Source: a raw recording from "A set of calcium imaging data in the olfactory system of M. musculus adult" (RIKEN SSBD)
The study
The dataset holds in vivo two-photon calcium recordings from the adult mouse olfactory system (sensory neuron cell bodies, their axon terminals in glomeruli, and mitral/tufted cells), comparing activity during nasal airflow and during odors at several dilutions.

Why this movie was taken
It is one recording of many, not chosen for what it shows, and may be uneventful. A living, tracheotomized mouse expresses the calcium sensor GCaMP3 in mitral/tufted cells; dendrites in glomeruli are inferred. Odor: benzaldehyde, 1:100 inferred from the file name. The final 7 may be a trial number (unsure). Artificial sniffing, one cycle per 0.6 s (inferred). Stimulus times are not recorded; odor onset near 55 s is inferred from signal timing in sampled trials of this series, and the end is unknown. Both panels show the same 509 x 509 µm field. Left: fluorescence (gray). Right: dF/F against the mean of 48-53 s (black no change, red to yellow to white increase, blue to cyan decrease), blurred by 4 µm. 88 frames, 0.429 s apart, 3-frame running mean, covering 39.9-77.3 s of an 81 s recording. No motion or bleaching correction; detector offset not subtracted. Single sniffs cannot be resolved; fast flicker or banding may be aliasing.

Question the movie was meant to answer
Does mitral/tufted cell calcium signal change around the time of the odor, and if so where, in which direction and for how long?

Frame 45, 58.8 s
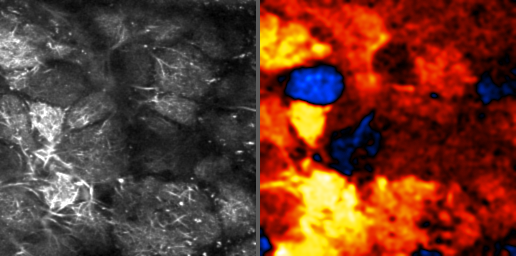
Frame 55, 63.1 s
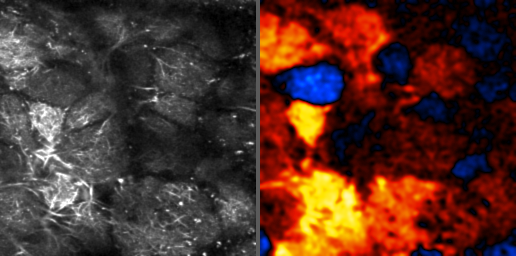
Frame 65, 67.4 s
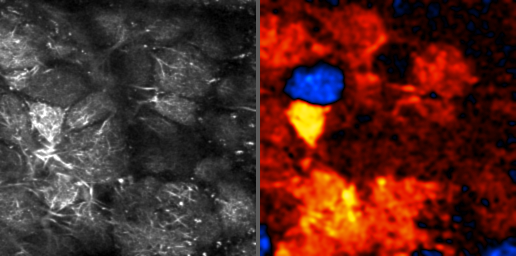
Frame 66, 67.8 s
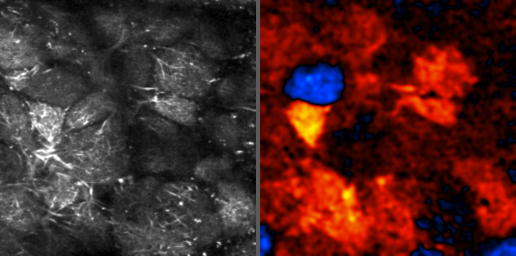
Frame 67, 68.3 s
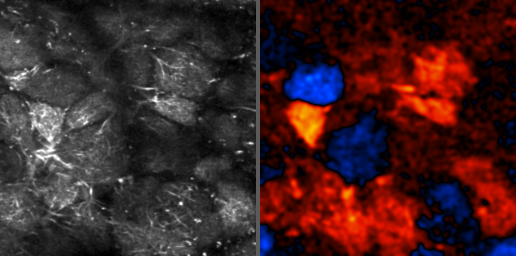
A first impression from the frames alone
A dendrite-shaped streak is suppressed many seconds before the rest of its glomerulus. In the close-ups, an elongated low-signal streak appears by 58.0 s and is seen in the same place at 58.8, 60.1, 61.0, 62.3, 63.1 and 65.3 s, while most of the tuft stays near baseline. When the whole outline falls at 68.3 s, the same line remains among its deepest parts until about 75 s. The notes call these patchy lows, but the repeated fibre-like shape suggests one process or a thin bundle. Sister cells of a glomerulus can differ in their inhibition, so this could be cell-specific suppression. A bright in-focus fibre may instead show suppression that diffuse contaminating light masks elsewhere in the tuft.

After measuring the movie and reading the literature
Averaging hides suppression shared with one bright dendrite
A bright dendrite in one mouse olfactory glomerulus seems to go quiet about ten seconds before its surroundings, but 23 of 27 other sharp structures there lose contrast at the same time, which the average over the glomerulus hides; whether this dendrite is also specially suppressed is unresolved.

Two limits come first. No z-stack, soma tracing or blank trial exists here, so the cause of the masking and the identity of the fibre are untested. And a model in which the whole glomerulus is suppressed equally predicts only about half of the fibre's raw fall.

The blue streak is real. It lies on a bright fibre, presumably a mitral or tufted dendrite, that enters the large tuft beside the oval glomerulus. After sharing the brief brightening at 55-57 s, the fibre falls 17%, 20% and 22% in displayed gray at 58-60 s in three of three trials, while the rest of the tuft changes by about +1%. It partly recovers, then falls again with the whole outline after 68 s. Its height drops 32-40% with unchanged width, and sampled shifts are at most 0.2 pixel, so motion and ordinary defocus do not explain it.

The headline, that it is suppressed many seconds before the rest of its glomerulus, does not hold. A raw average mixes sharp dendrites with diffuse light. Using fine image contrast, which ignores smooth added light, 23 of 27 other bright tuft structures fall at 58-60 s in all three trials and below their own pre-odor minimum, with median 0.75. Three to seven of 27 are below baseline in all trials in pre-odor windows. The result survives three filter widths and holds for 19 of 22 structures far from the fibre. The tuft and fibre fall in the same frames. Controls behave: 0.40 in a suppressed glomerulus, 1.70 in excited structures, 1.01 in a dark region that brightens 17%.

Averaging the tuft, and the 4 µm blur of the color panel, could therefore produce the apparent delay. They could not produce the fibre's fall. That diffuse light comes from excited neighbours is inferred; activity in unresolved fine processes would look the same.

Whether this fibre is specially suppressed is open. As a whole it is ordinary: 9 of 27 structures fall more. But its upper end falls more than all 27 and more early than late, unlike most, while the deeper end shows the reverse. Two of 27 structures rise. This upper end borders another glomerulus, which makes it less safe.

The nearest opened paper, PMC5890244, already shows that sister cells of one glomerulus can be excited or inhibited by the same odor. No source paper was found. What remains is a caution from one glomerulus and one odor: a tuft average can hide a fall that its sharp structures show.

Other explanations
1. Uniform suppression does not hold and this fibre, or a thin bundle, is suppressed more strongly early (about 20%). For: unexplained excess in checks. The fibre's upper end is deeper than all 27 tuft structures at 58-60 s (0.41), and its fall is greater early than late (0.41 vs 0.70), as in only 8 of 27 structures on average. Structure differences repeat between trials (Spearman 0.83, 0.54, 0.58; pre-odor -0.20, 0.13, -0.34). Against: whole-fibre gain is unexceptional, 9 of 27 structures fall more (11, 9, 7 by trial); early-minus-late ranks 11th of 28; the deeper end reverses to early 0.75, late 0.54; the extreme upper point lies at the edge of the oval neighbour, where the local contrast template is less safe. Comparison is weak: one fibre (two points in a check, P = 0.54).
2. Resolved dendrites suppressed while unresolved fine processes stay active (about 7%). Not separable from diffuse light here.
3. Focus shift or motion (about 2%). Against: unchanged width, small shifts, excited and dark regions keep contrast, three trials agree.
4. Noise, bleaching or saturation (about 1%). Against: repeats, partial recovery, no fibre saturation.

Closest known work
Nearest: PMC5890244 (opened, passages). Sister mitral/tufted cells of the M72 glomerulus in awake mice give differing excitatory, inhibitory or no responses to most ligands. Same: differences among cells of one glomerulus. Differs: unit recordings, no dendrite imaging. Left as new: little; only that here a tuft average hides a fall seen in 23 of 27 resolved structures, in one glomerulus and one odor.
PMC8059884 (opened, passages): suppressive calcium responses nearly always accompany reduced glutamate signal; calcium in tuft, dendrite and soma corresponds closely. No fibre-against-tuft mismatch in the passages read.
PMC11908152 (opened, passages): suppressed mitral/tufted glomeruli under two-photon; argues that out-of-focus light mixes response types in epifluorescence. Differs: between glomeruli.
PMC6597857 (opened, passages): infrequent inhalation-linked suppression under artificial inhalation.
PMC6175855 (abstract only): neuropil follows input while fewer mitral cells respond.
PMC6474342 (not available).

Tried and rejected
Motion, focus, saturation and single-trial noise: rejected. Filter width and fibre halo as causes of the tuft's fall: rejected by widths 3, 4, 6 px and by structures beyond 12 px.
Pre-odor null: 3-7 of 27 structures are below 1 in all trials in single six-frame windows, against 23 of 27 at 58-60 s; but 18% of individual null gains are below 0.9, so single-structure values are noisy.
Fibre as a clear outlier: not supported for the whole fibre, not excluded for its upper end. Uniform suppression as a complete account: not supported, since it predicts about half the fibre's raw fall.
Lower-threshold dim structures gave unstable gains (-0.58 to 1.94) and were dropped. Grid patches gave no truly inert control.

